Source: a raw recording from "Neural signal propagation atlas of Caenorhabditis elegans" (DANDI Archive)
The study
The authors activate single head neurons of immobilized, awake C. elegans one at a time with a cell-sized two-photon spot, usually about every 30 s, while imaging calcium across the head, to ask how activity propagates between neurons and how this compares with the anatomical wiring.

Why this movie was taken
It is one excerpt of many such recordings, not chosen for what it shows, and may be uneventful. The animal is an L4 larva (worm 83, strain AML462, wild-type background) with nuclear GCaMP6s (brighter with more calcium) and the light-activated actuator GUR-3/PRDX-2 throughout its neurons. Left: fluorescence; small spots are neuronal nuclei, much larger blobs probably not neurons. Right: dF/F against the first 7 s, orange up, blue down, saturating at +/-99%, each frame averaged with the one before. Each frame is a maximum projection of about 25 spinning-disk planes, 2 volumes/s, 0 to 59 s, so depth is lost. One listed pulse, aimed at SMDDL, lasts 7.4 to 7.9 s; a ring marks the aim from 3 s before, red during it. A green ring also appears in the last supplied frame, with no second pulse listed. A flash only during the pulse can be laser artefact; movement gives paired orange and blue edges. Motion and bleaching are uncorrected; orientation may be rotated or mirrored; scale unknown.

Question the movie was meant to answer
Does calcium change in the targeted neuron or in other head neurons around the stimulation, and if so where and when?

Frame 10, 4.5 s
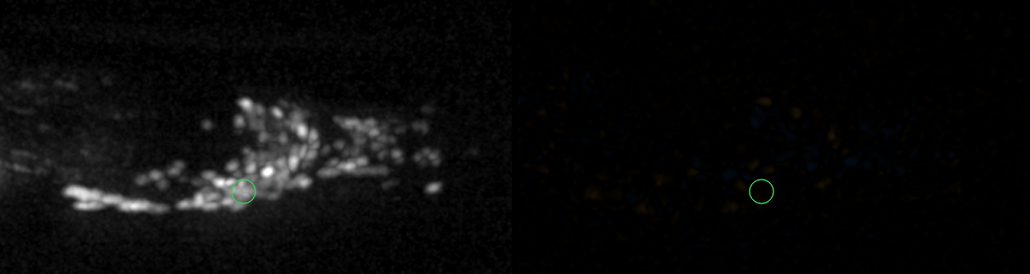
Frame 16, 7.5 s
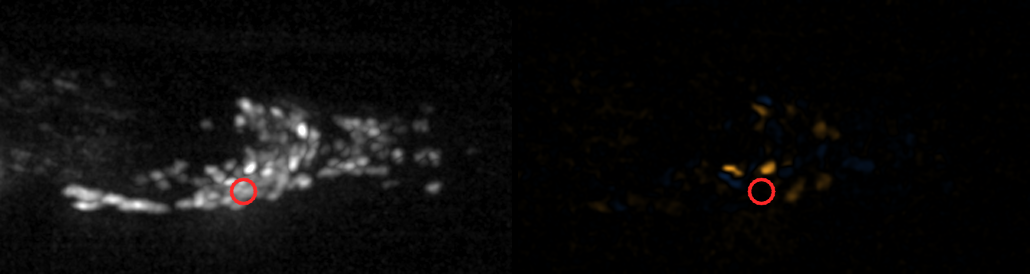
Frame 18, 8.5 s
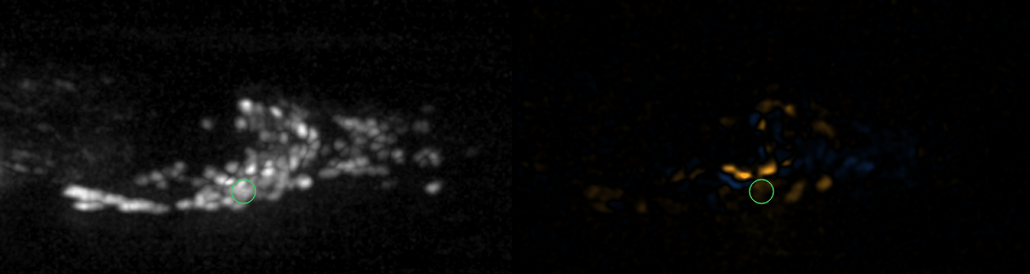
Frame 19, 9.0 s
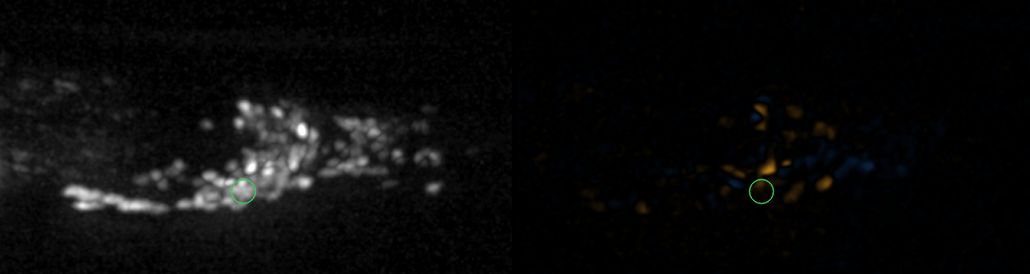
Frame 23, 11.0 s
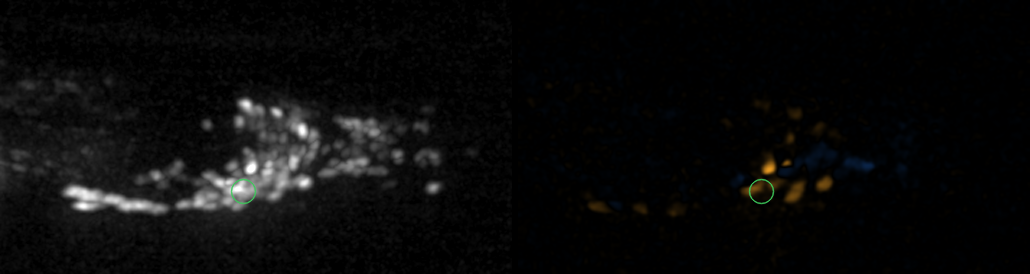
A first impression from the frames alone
Two groups of head neurons seem to switch in opposite directions at both ends of the movie. Seen: from about 2 s, before any light, the nuclei near SMDDL rise while the ventral group nearer the nose fades. Near 55 s that ventral group returns, its brightest member almost doubling by 57 s, as the nearer nucleus ahead falls almost to baseline and the farther one weakens. Established: immobilized worms show alternating brain-wide states. Inference: the movie may contain one full spontaneous state, with the pulse delivered early in it. The long 'target response' would then partly reflect that state, since it rises and subsides inside it.

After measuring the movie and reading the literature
Some worm head neurons changed before the laser
In one immobilized worm, 5 of 24 hand-chosen head nuclei brightened and 4 dimmed in the 7 s before a laser pulse, and 3 of the 24 clearly reversed direction at the end, but the swap was not a clean two-group switch and the targeted cell itself rose only from the pulse.

The first reader saw two sets of head neurons move in opposite directions before the laser fired, swap back near the end, and suggested that the pulse to SMDDL fell inside one spontaneous state.

What could not be tested comes first. No long recording of this worm, no cell identities and no second SMDDL pulse are available, so the state itself, its cause and its effect on the response remain inference.

Activity before the pulse is real for two nuclei without any choice of region: of 53 nuclei found automatically, the dorsal neighbour C and the far nucleus ahead of SMDDL rise significantly, and none falls. The opposite movement appears only in hand-chosen regions: 5 of 24 rise and 4 fall, including two ventral nuclei, V2 and V3. The brightest ventral nucleus, V1, falls from 70 to 56 counts, but that alone is not significant after correction.

At the end V1 rises from 40 to 72 and passes both tests. Three of 24 chosen nuclei, A, C and V2, reverse significantly; blindly, 0 of 53 do. Some evidence favours a linked switch: E turns up at 48.75 s as A, A2 and B turn down at 47.75-49 s, and SMDDL's late decline overlaps V1's return. Other evidence opposes it: V1 steps about 5 s after those turns, C had left its high level by 34-38 s, and the ventral group is uncorrelated with A/A2/B over 10-50 s (-0.22, p = 0.35), although it is negatively correlated with SMDDL (-0.40, p = 0.028).

SMDDL's site is flat before the pulse and climbs from it. Its onset is therefore not part of the earlier drift. Its duration may or may not be; the trace saturates.

Could processing produce this? The left panel is not averaged in time, so it cannot smear post-pulse change backwards; the right panel averages only with the earlier frame. The maximum projection can mix nuclei at different depths and hide the dimmer one, so each trace may contain more than one cell, and this could shift apparent timing. Spatial and 3-plane smoothing add to that. A 59 s excerpt can make slow, unrelated drifts look anti-correlated at its ends, and can cut off onsets: several may predate the clip. Motion is sub-pixel apart from a small jolt at 6.5-8 s.

In five other movies, strict testing finds pre-pulse drift in two, one nucleus each, and opposite signs in none. Opposing slow activity in immobilized worms is published (PMC7014571), and the source paper presumes state dependence. The lesson is small: in this trial, A, B and C would look like responses to SMDDL, yet all three began to rise before the light.

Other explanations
1. After-effect of a previous pulse (about -22 s if on the 30 s schedule), about 15%. For: clip is late in the recording. Against: onset over 20 s late. Untestable here, so 'spontaneous' is unproven.
2. Chance plus region choice for the opposite-sign early part, about 15%. For: 0 of 53 falling in the blind test; V1's early fall not FDR-significant. Against: V2, V3, G and O pass FDR among 24.
3. Motion or depth shift, about 5%. For: jolt at 6.5-8 s; tilt not measurable. Against: sub-pixel shifts, fixed discs agree, V1 in the same place, bystanders flat.
4. Bleaching, under 3% for the reversing cells: V1 returns to its start value. It may contribute to slow declines in H, K, N.
5. Hidden pulse near 38 or 55 s, under 5%: glow measure finds the listed pulse (z 3.2-3.4), no comparable peak.
6. Propagation from SMDDL: cannot explain onset of A, B, C; may add to their later size.

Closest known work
Nearest: PMC7014571 (opened by passages): in immobilized worms forward- and reverse-active neurons are positively correlated within and negatively between groups (cycle about 0.05 Hz); SMDD/RMED oscillate antagonistically to SMDV/RMEV. Same: opposing groups over tens of seconds without movement. Differs: identified cells and long recordings; no single-neuron pulse.
PMC13661047 (opened by passages): AVA/RME anti-correlated and long-lasting, SMDD/SMDV anti-correlated and faster, in restrained worms with bacterial stimuli.
PMC10632145 (opened, source): state dependence presumed, not tested per state in the passages read.
PMC6624016 (abstract only): activity loops predict motor commands.
Left as new: only that this one trial's pulse fell on such activity.

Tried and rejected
Registration for motion: changes survive. Blind permutation test on all nuclei in six movies: went largely against the two-group claim (2 of 53 up, 0 down; 0 of 53 reversing). Same test on 24 hand-chosen regions: 9 of 24 early, 10 late, 3 reversing. Sustained anti-correlation: absent for A/A2/B over 10-50 s, present for SMDDL. My earlier draft said mixed-sign drift repeats in 3 of 5 movies; the strict test gives 0 of 5, so that is withdrawn. Hidden pulse: none found. A check gave no output and a check stopped on an error; rerun as 20/25 and 15. Unsaturated proxies for SMDDL were too noisy.

